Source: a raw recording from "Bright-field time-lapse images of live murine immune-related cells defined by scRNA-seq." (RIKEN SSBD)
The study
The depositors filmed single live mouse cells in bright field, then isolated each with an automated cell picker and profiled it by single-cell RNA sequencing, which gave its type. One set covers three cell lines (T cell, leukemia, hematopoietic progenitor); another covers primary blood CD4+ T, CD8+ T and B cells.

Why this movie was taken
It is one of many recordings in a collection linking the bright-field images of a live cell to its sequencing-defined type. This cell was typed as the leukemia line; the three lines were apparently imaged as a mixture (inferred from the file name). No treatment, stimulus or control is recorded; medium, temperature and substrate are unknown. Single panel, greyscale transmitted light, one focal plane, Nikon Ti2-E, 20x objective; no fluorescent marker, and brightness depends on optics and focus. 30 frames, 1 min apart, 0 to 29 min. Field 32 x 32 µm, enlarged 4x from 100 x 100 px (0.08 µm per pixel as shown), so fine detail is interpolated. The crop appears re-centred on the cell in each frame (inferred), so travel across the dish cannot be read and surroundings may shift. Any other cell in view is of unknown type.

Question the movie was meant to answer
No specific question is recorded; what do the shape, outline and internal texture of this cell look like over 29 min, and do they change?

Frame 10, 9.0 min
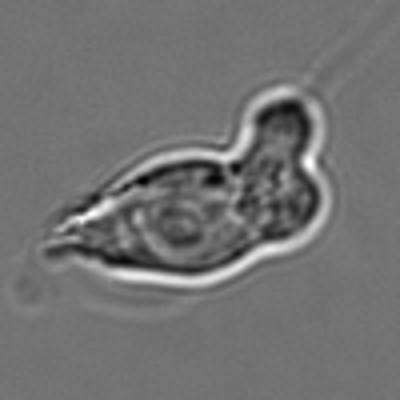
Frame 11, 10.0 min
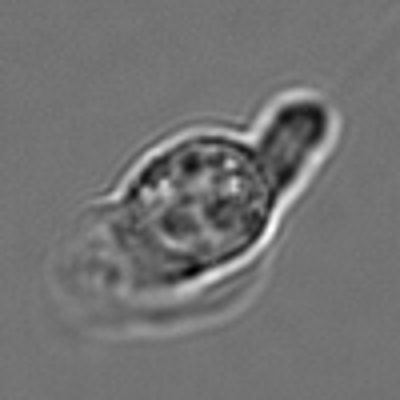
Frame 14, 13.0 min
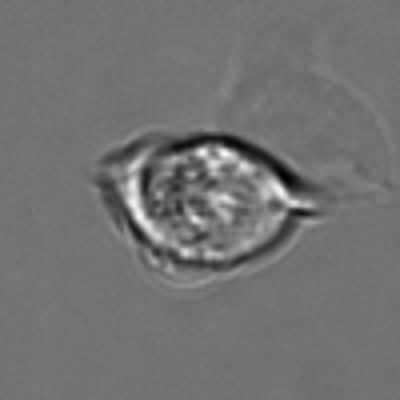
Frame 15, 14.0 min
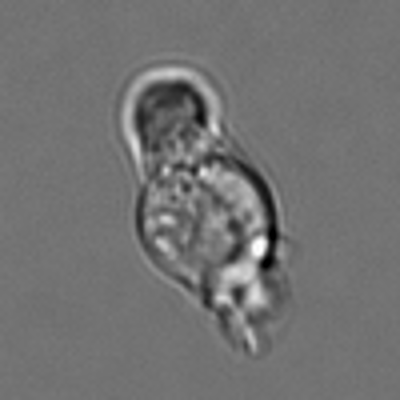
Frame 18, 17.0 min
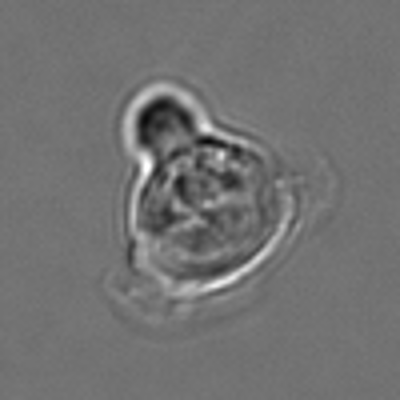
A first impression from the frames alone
The 12 to 14 min jump may be a tether recoil of one cell instead of a switch of cells. The notes treat the jump as a likely switch to another cell because crawling about 20 µm per min backward is implausible. Recoil would not need crawling. By the notes' measurements, the 13 min cell lies 21 µm behind the 12 min position on the knob side, and the 14 min cell a further 19 µm on, about 40 µm in total. The two steps are therefore nearly collinear and run roughly the way the strand pointed at 12 min. Knob and strand are lost at 13 min, as expected if the rear were reeled in. Edge contrast is inverted all round at 13 min, along one flank at 14 min, and normal at 15 min, as expected of a cell that lifted off and settled again. This is inference: a stretched tether whose front attachment failed could pull the cell back. Against it, a wide thin fan already lies on the side the cell moves to, and such a long elastic pull is not documented here. A stage offset at 13 to 14 min would also keep the same cell.

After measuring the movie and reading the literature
A tethered leukemia cell rushes back 40 micrometres
In one film, a crawling mouse leukemia cell trailing a thin strand went back about 41 µm in two minutes and settled on its own earlier path with a strand on the same line as before, so it is very probably one cell and not a mix-up of two; whether the strand pulled it or it crawled back is untested.

This is one event in one cell, seen in 1 of 6 movies. Nobody can say from these crops what moved the cell: the uncropped field, faster frames and force are missing.

The first reader asked whether the jump at 12 to 14 min is one cell recoiling on its tether or a change of cells. A change of cells is now very unlikely; elastic recoil is only one of the readings left.

The crops carry a faint fixed background. Registering it put all 30 frames on one map, with closure errors under 0.4 µm, and placed the 13 and 14 min frames independently. The pattern recurs in a movie from another plate, so the map is in camera coordinates. Cropping hides about half of each old site, and re-centring alone could mimic a jump without this map.

On the map the cell moves 21.5 and 19.3 µm back, against at most 15.8 µm in other steps. It settles 0.6 to 1.0 µm from its own outbound track.

Same cell, same strand? A line fixed in advance from the 8 to 12 min strands was measured after the jump. In the three measurable frames a strand lies within 0.5 µm of it, and none lies on a line displaced with the jump. This speaks against a switch and against a stage shift. The visible parts of old sites are empty afterwards, and no strand leads onward from the 12 min site. Against certainty: another movie probably contains a tracker switch, and interiors cannot be matched.

Was it recoil? For: the cell moves toward the side its strand comes from, and the strand is back afterwards. Against: the steps run 12 to 14 degrees off the direction to the fitted anchor; the cell ends 6.6 µm off the strand line; two similar one-minute steps are slow for an elastic snap (general knowledge); a thin fan lies on the advancing side. The anchor and a length of about 71 µm are extrapolated, because lines at 8 to 12 min nearly coincide and the 4 min line misses by 9.8 degrees. Tension is not shown. Inverted edges do not prove lift-off, since the other knobbed cell shows them without jumping. Slow reeling-in, crawling back, or flow on a tethered cell all remain.

The nearest paper opened shows load-bearing neutrophil tethers whose breakage causes forward jumps under flow. Left as new is a backward displacement of a crawling cell with its strand still in place, seen once.

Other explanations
1. Active reversal and crawling back near its own track (about 30%). For: fan ahead of the cell, even pace, landing on the path and not on the strand line, forward steps up to 15.8 µm/min. Against: the two fastest steps of the movie; knob lost at 13 min.
2. Flow or plate disturbance moving a cell still held by its strand (about 10%). Not testable without neighbours.
3. Tracker switch (about 6%). For: probable switches in plate13_14; 51-62% of the old footprints lie off-crop; interiors cannot be matched. Against: strand back on its old line, missing onward strand, landing on the track.
4. Stage shift (about 4%). For: positions are camera coordinates. Against: strand on the old line and not on the displaced one; different shape at each step. A search for a dish-fixed background at the shift lag found nothing (r 0.09, background maximum 0.22), but it had no positive control and counts for little.
5. Registration error: excluded by closure and independent placement.
6. Strand as a slack trail: at 8-12 min a taut line and a laid trail coincide. At 7 and 8 min the strand lies at 55 and 47 deg while the chord to the previous knob lies at 19 and -4 deg, which favours a swung line; tension is not shown.

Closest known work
Nearest: PMC4928115 (opened): neutrophil tethers of 1-30 µm bear load, and breaking one causes a forward microjump under flow. Same: load-bearing rear tether that affects cell movement. Differs: rolling under shear, forward release. Left as new: a crawling leukemia cell carried about 41 µm backward with its strand still in place; n = 1, cause untested.
PMC8257581 (opened): MDCK cells on patterned tracks return along their own footprints. Differs: epithelial, hours to days, no tether.
PMC3808352 (opened): neutrophils with a retraction defect keep an anchored elongated tail; the passages read describe no cell body pulled back.
PMC9630475 (opened): infected neutrophils with long uropods and trailing fibres; no recoil in the passages read.
PMC10431918 (opened): elongated uropods without CD31; no recoil in the passages read.
PMC8230032 (abstract only): review of neutrophil tethers about 20 µm long.

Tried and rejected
Consecutive-pair registration left 12->13 and 13->14 unlinked; all-pairs registration solved it. Edge inversion as a sign of lift-off: not specific. Apparent 20 µm steps in early plate13_14: discarded, frames not linked to the rest. Unconstrained strand fit failed on fans or halos. Free strand fits at 14-17 min scored only 4.2-5.5 against nulls of 2-5; the preset-line test replaced them, in which 16 min was not measurable. The 13 min line inside the fan (15 vs nulls 7-10) is not used. A single fixed anchor through the whole movie: not shown; 18-26 min lines point 7-13 deg from the earlier point. Dish-fixed background search: uninformative. Searches for tether recoil in leukocytes gave no direct match.

